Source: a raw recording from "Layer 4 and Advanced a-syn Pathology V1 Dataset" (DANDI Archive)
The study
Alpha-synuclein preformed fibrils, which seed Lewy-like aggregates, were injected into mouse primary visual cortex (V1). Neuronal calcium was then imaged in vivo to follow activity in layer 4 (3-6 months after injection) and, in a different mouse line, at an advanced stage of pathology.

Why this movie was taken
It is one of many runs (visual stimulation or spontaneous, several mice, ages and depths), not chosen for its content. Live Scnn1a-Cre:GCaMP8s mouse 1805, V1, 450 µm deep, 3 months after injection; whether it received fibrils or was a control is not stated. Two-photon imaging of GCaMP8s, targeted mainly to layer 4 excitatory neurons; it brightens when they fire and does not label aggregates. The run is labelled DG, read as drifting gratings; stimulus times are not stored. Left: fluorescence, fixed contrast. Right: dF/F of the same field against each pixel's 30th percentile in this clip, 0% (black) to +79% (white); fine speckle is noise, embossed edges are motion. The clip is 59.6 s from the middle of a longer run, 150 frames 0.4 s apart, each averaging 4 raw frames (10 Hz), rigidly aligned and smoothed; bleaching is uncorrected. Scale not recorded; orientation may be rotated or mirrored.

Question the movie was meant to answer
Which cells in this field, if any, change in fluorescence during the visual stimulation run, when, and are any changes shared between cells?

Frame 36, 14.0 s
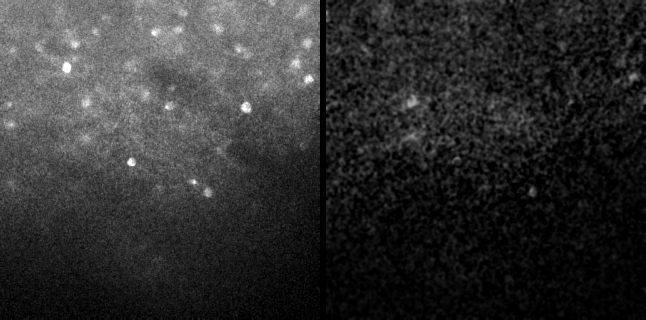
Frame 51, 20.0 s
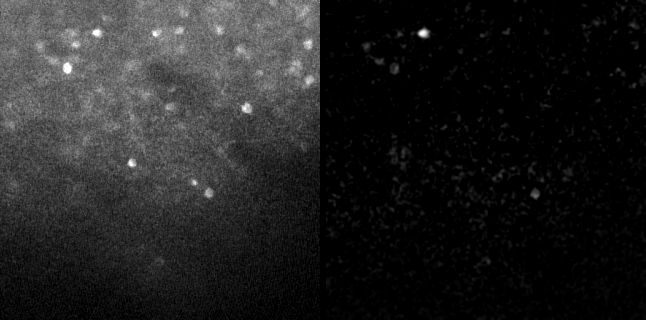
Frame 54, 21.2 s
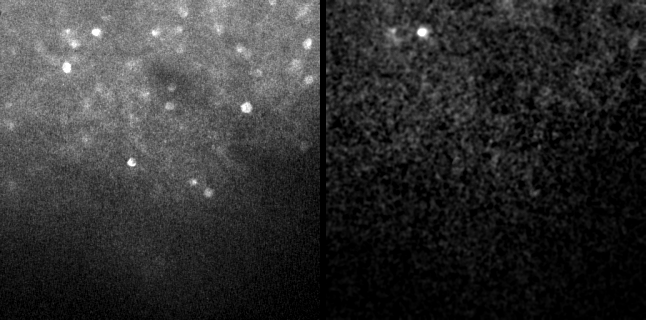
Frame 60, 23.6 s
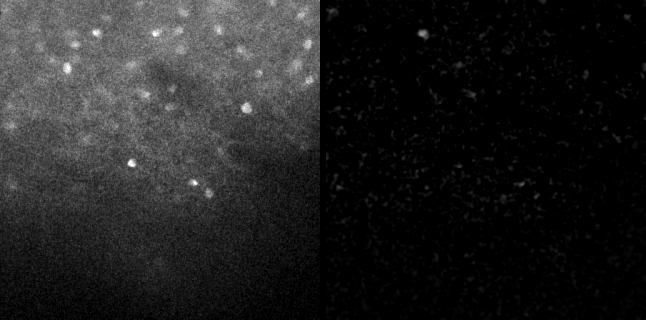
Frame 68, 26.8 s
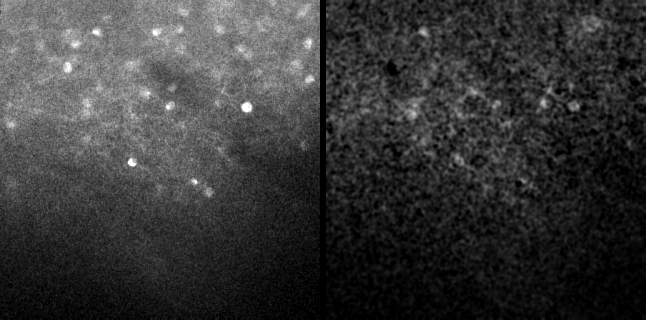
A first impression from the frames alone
The gap-border neuron bursts only in the early part of the 4 s neuropil cycle. The notes put its clear burst onsets at about 8.4, 21.6, 24.8, 28.8, 40.0, 48.4, 52.8 and 56.0 s. Taken modulo 4 s, these fall at 0.4, 1.6, 0.8, 0.8, 0.0, 0.4, 0.8 and 0.0 s, so all eight lie in the first 1.6 s after the nominal neuropil trough, yet many cycles have no burst. This would fit a tuned cell that answers some gratings soon after onset. It makes stimulus drive more plausible than the notes allowed. The test is post hoc with eight events, and the weaker rise near 6 s and the faint signal at 43.6-44.0 s lie outside that window. The bursts far exceed the haze, so the background rhythm alone cannot create them.

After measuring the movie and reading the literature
One neuron fires in step with a 4-s cycle
A bright neuron in mouse visual cortex tends to have its largest bursts in the first 1.6 seconds of a repeating 4-second cycle but skips many cycles; some cells keep this 4-second rhythm in all four grating runs checked and almost none do in two spontaneous runs, so it is most likely an ordinary visual response.

The deciding tests, stimulus log and grating identity, cannot be run, so visual drive is inferred here.

The neuron beside the dark gap does fire. Soma and proximal dendrites brighten together, with disc-averaged dF/F of 25-50% against a field rhythm of about 4%. The first reader's times are right to about one frame. But the bursts are not 'only' early: the steepest rise is in the first 1.6 s in 11 of 15 cycles. All 11 rises above 15% start there (p=0.0004), falling to 12 of 15 above 6% (p=0.09); the unsaturated ring gives p from 0.38 to 0.02, and a stricter detector p=0.053.

With cycles rotated independently the dF/F trace is locked at 4.0 s (p=0.006). Regressing out surround, field and shifts leaves p=0.001-0.002, with both halves peaking at similar phase. Two results cut against this: dividing the ring by the field gives p=0.12, and the six burst cycles carry the effect, since nothing is significant without them. One neighbouring period also reached p=0.038.

Stronger support comes from other cells. After background regression, 8/26 cells here and 18/60, 11/58 and 16/60 in the other grating runs opened are locked at 4.0 s, against 0/60 and 2/52 in two spontaneous runs. These four runs come from three mice. Most cells (151 of 204) were not locked by this test. Rings of six other bright cells in this field show no locking, so the rhythm is not simply imposed on bright objects. Four-frame averaging could alias a fast signal weakly, but not make such bursts.

I infer a trial period near 4 s and a visually driven, unreliable neuron (about 80%). Tuning is untested: neither this cell's amplitudes nor the population reveal a reliable repeating order, and plain trial-to-trial failure explains skipped cycles equally well. Nor is 'soon after onset' shown: the neuropil trough is not stimulus onset, the field has a second peak near 2.8 s, and other locked cells peak at 2.4-3.6 s. Arousal is not excluded. No link to alpha-synuclein or to the gap is shown.

The biology is familiar: most layer 4 cells of mouse V1 respond to gratings (PMC7092962), and neuropil is more reliable than single cell bodies (PMC5519560). No paper for this dataset was found. What is left is a modest by-product, a 4 s clock recovered in grating runs without stimulus logs.

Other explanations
1. Chance alignment of irregular spontaneous bursts (about 12%). For: six burst cycles carry it, post hoc choice, p from 0.0002 to 0.38 by estimator, 3.6 s control p=0.038. Against: both halves agree in phase, jackknife holds after regression, and cells lock in DG but not spontaneous runs.
2. Field haze or common brightness change (about 5%). For: the field varies 3-4.5% at 4 s even in dim tissue, and dividing the ring by the field weakens the result to p=0.12. Against: bursts are roughly 6-12 times larger, fill dendrites, survive regression, and rings of 6 of 6 other bright cells are not locked by the same test (p=0.11-0.87).
3. Motion or focus (about 3%). Against: residual shift SD 0.1-0.2 px; regressing shift leaves p=0.001-0.002; sharpness varies about 1%. For: the horizontal shift itself has a weak 4 s tendency (fold -0.13 to +0.09 px, p=0.063).
4. Averaging or display: four-frame averaging would alias 2.25 or 2.75 Hz to 0.25 Hz at 10-12% gain, and a 2 Hz grating or other signal to 0.5 Hz at 25%. It could add to the 0.5 Hz peak but not make multi-frame bursts of 25-50%. The clip's 30th-percentile baseline is constant in time, so cannot create a rhythm. Clipping flattens burst peaks.
5. Trial-locked arousal or running rather than retinal drive: not testable.
6. Fibril effect or special gap-border property: injection unknown; nothing seen requires either; locked cells lie across the field.

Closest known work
Nearest: PMC7092962 (passages opened): two-photon imaging of mouse V1 by depth with drifting gratings; about 90% of layer 4 neurons responsive, with measurable orientation selectivity. Same: layer 4 cells driven by gratings. Differs: 6.5 s stimuli with 13 s blanks, known stimulus times, no fibril model in the passages read. What is left as new: only one cell's unlogged example and the recovery of a 4 s clock in this dataset.
PMC5519560 (passages opened): V1 layer 2/3 neuropil follows gratings more reliably than variable cell bodies. Differs: layer, indicators, logged stimuli about 2 s apart.
PMC6971207 (passages opened): Scnn1a-Cre layer 4 somatic and neuropil calcium with gratings; one-photon prism imaging and familiarity plasticity.
PMC8643497 (passages opened): fibril-injected mice have hyperactive layer 2/3 somatosensory cells; other region and layer, whisking rather than gratings.

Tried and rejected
- Common early phase for all cells: rejected. Pooled onsets of 13 cells have R=0.06 and 0 of 13 cells reach p<0.05 with that sparse-onset test (this cell 0.053); the script then crashed on a DG movie, so this onset test has no spontaneous control. It was replaced by the rotation test.
- Neuropil spectrum alone as control: inconclusive; one spontaneous run has a bump near 0.248 Hz and 1.9% folded amplitude.
- Stimulus tied to absolute raw-frame number: field phases differ among DG runs (0.4, 2.97, 0.83, 0.11 s).
- Repeating stimulus sequence: no stable lag.
- 0.25 Hz power with partial background subtraction: vulnerable to leftover field signal, since the clipped steady cell also scored; its ring is not locked after regression (p=0.40).

